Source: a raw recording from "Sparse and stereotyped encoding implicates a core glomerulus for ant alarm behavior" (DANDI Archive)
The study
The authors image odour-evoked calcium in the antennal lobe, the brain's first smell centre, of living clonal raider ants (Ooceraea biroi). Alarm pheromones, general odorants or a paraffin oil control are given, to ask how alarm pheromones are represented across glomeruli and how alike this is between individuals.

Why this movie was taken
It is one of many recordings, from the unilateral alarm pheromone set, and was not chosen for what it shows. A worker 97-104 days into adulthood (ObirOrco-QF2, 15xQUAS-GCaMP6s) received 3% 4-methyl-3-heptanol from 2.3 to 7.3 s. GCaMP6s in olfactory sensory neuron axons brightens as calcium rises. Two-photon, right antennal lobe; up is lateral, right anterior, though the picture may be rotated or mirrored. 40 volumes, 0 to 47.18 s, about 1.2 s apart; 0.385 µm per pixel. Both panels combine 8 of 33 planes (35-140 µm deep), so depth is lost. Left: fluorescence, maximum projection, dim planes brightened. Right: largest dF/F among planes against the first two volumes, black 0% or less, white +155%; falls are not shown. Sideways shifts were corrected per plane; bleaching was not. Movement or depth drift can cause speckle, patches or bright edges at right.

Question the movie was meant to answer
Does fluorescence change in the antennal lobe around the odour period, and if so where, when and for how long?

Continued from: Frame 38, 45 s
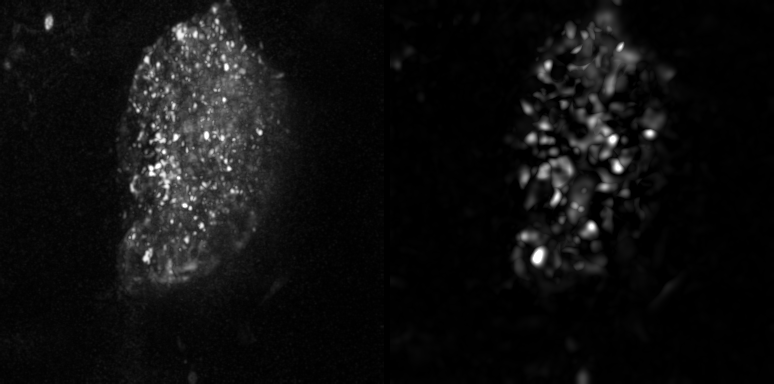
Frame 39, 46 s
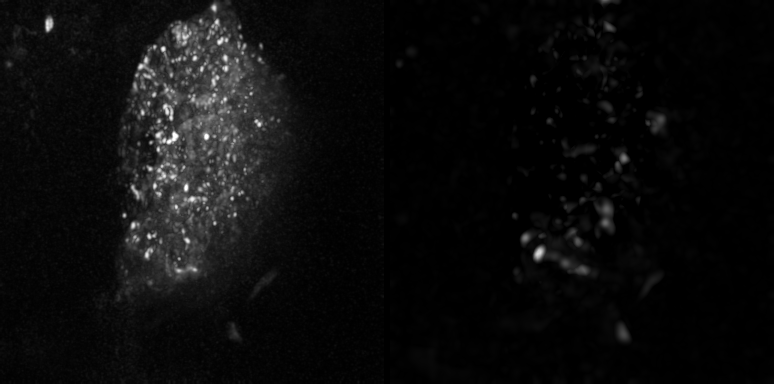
About 39 s after the pheromone pulse ended, the brain has probably lurched again, close to the position it briefly reached at 42 s, and the lobe's widespread apparent signal has collapsed within one volume. The double-lobed posterior patch, the mid-lobe spot and the lateral haze disappeared together as the terminals' grain rearranged. The bar-like axon segment became clear again in the medial half, with a patch of about 8 by 13 µm beside it, much as at 42 s. Outside the lobe, the curved tissue thickened and a spot farther medially jumped about 25 µm. Sensory terminals falling silent together would not move that tissue, so displacement remains the better explanation.

The posteromedial site kept its place but narrowed and dimmed slightly, as if its swelling were partly leaving the planes. It is nevertheless more than twice as bright as when the lobe lay in a similar position at 6-13 s, so the calcium in it has probably risen and stayed up. A patch roughly 8 µm wide at the anterior border also survived; local calcium activity there is likely, but it is too late to be tied to the odour.

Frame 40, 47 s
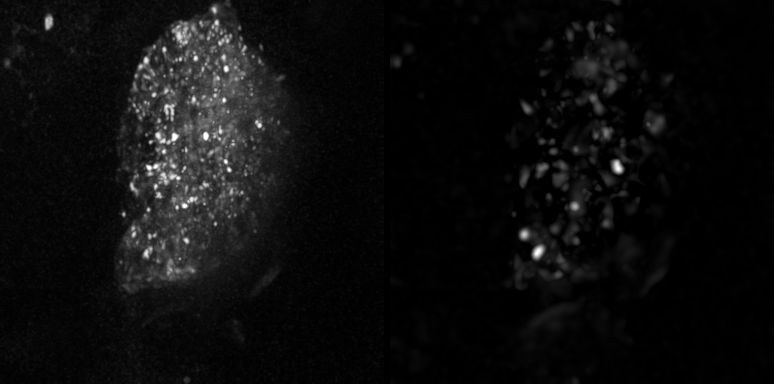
About 40 s after the pheromone pulse ended, the brain has probably swung away from its 46 s position, back near its long-held one, and terminals across the lobe brighten again in this last volume. Patches reappeared through the posterior half and the lateral haze returned, while the bar-like axon segment vanished and the large patch beside it shrank to a dim remnant. Tissue beyond the medial border changed too: one spot disappeared and a faint arc emerged, which receptor firing would not explain.

The mid-lobe spot, about 6 by 7 µm, is back in its place near the top of the dF/F scale. It first lit at 34 s and has returned after each excursion, so its terminals have probably stayed full of calcium. The posteromedial site and the anterior-border patch also kept their places. The posterolateral-edge glomerulus has not returned with the position, so its calcium has probably cleared.

Overall, the sensory terminals show no broad response. That edge glomerulus, which lit from about 10 s, was strongest at 17 s and then faded, is the best candidate for a pheromone response; the posteromedial core at 8-10 s is a weaker one.

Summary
Olfactory sensory neurons carry odour-evoked spikes from the antenna to glomeruli, where calcium enters their terminals and GCaMP6s reports it. Output neurons are unlabelled. The terminals' grain had already rearranged before odour (0-1 s), which suggests depth movement. During the pheromone pulse (2.3-7.3 s), weak haze and patches came and went with further shifts. At 8-10 s one posteromedial core stood within a dimmer patch about 14 µm wide, and was largely gone by 11 s. From about 10 s a small glomerulus at the posterolateral edge brightened in place, was strongest at 17 s, fell to about half by 33 s and was gone by 45-47 s; it stayed lit at 13 s, when movement darkened most other sites. A posteromedial axon swelling, in view from the start, brightened about twofold between 15 and 28 s and stayed bright. Two mid-lobe puncta lit at 34 s among mostly unchanged neighbours. From about 15 s the brain mostly held a displaced position, with small swings, a brief shift at 39 s and larger excursions at 42, 45 and 46 s. Most other signals changed together with tissue outside the lobe, so movement probably produced them.

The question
Yes, locally; not across the lobe. The best candidate is the posterolateral-edge glomerulus: it rises from about 10 s, roughly 2.4 s after delivery ended, and declines over tens of seconds while the axons around it keep their places. The same spot responded to 4-methyl-3-heptanone in another trial with this ant, but not in a second 4-methyl-3-heptanol trial. Earlier recordings in this species found sparse alarm-pheromone responses and measured their peak in volumes 9-14 [PMC11265976], which fits the timing. The posteromedial core at 8-10 s is a second candidate: it is the strongest local rise against volumes in a similar position, but it shifted by about 3 µm and lasted only two volumes. This one trial has no oil control, so it cannot show that odour caused either. The posteromedial swelling and the mid-lobe puncta are probably real local rises, but start about 7 and 27 s after delivery ended. A fall in calcium cannot be seen in this map.

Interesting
1. The mid-lobe puncta at 34 s lie within about 4 µm of a glomerulus that responded in two other alarm-pheromone trials with this ant, from about 6 s to 4-methyl-3-heptanone and about 11 s to 4-methyl-3-heptanol. Whether they are the same glomerulus firing spontaneously or very late is a guess. Repeated odour, oil and no-stimulus trials with three-dimensional registration would tell.

2. The brain seems to swing between recurring positions, most clearly at 15-18 s and 39-47 s. Movement is very likely, and larger than in the other trials examined; its source (breathing, haemolymph pulsation or muscle) is a guess. Because 1.2 s sampling may alias faster rhythms, fast single-plane imaging of a calcium-insensitive marker alongside body-movement video could identify it.

3. The posteromedial swelling doubled its brightness and did not recover by 47 s. Lasting firing of one receptor type, failing calcium clearance in a damaged axon, or slow depth drift could each do this; calcium is likelier than drift because neighbouring puncta did not follow. A calcium-insensitive second marker in the same axons would separate them.

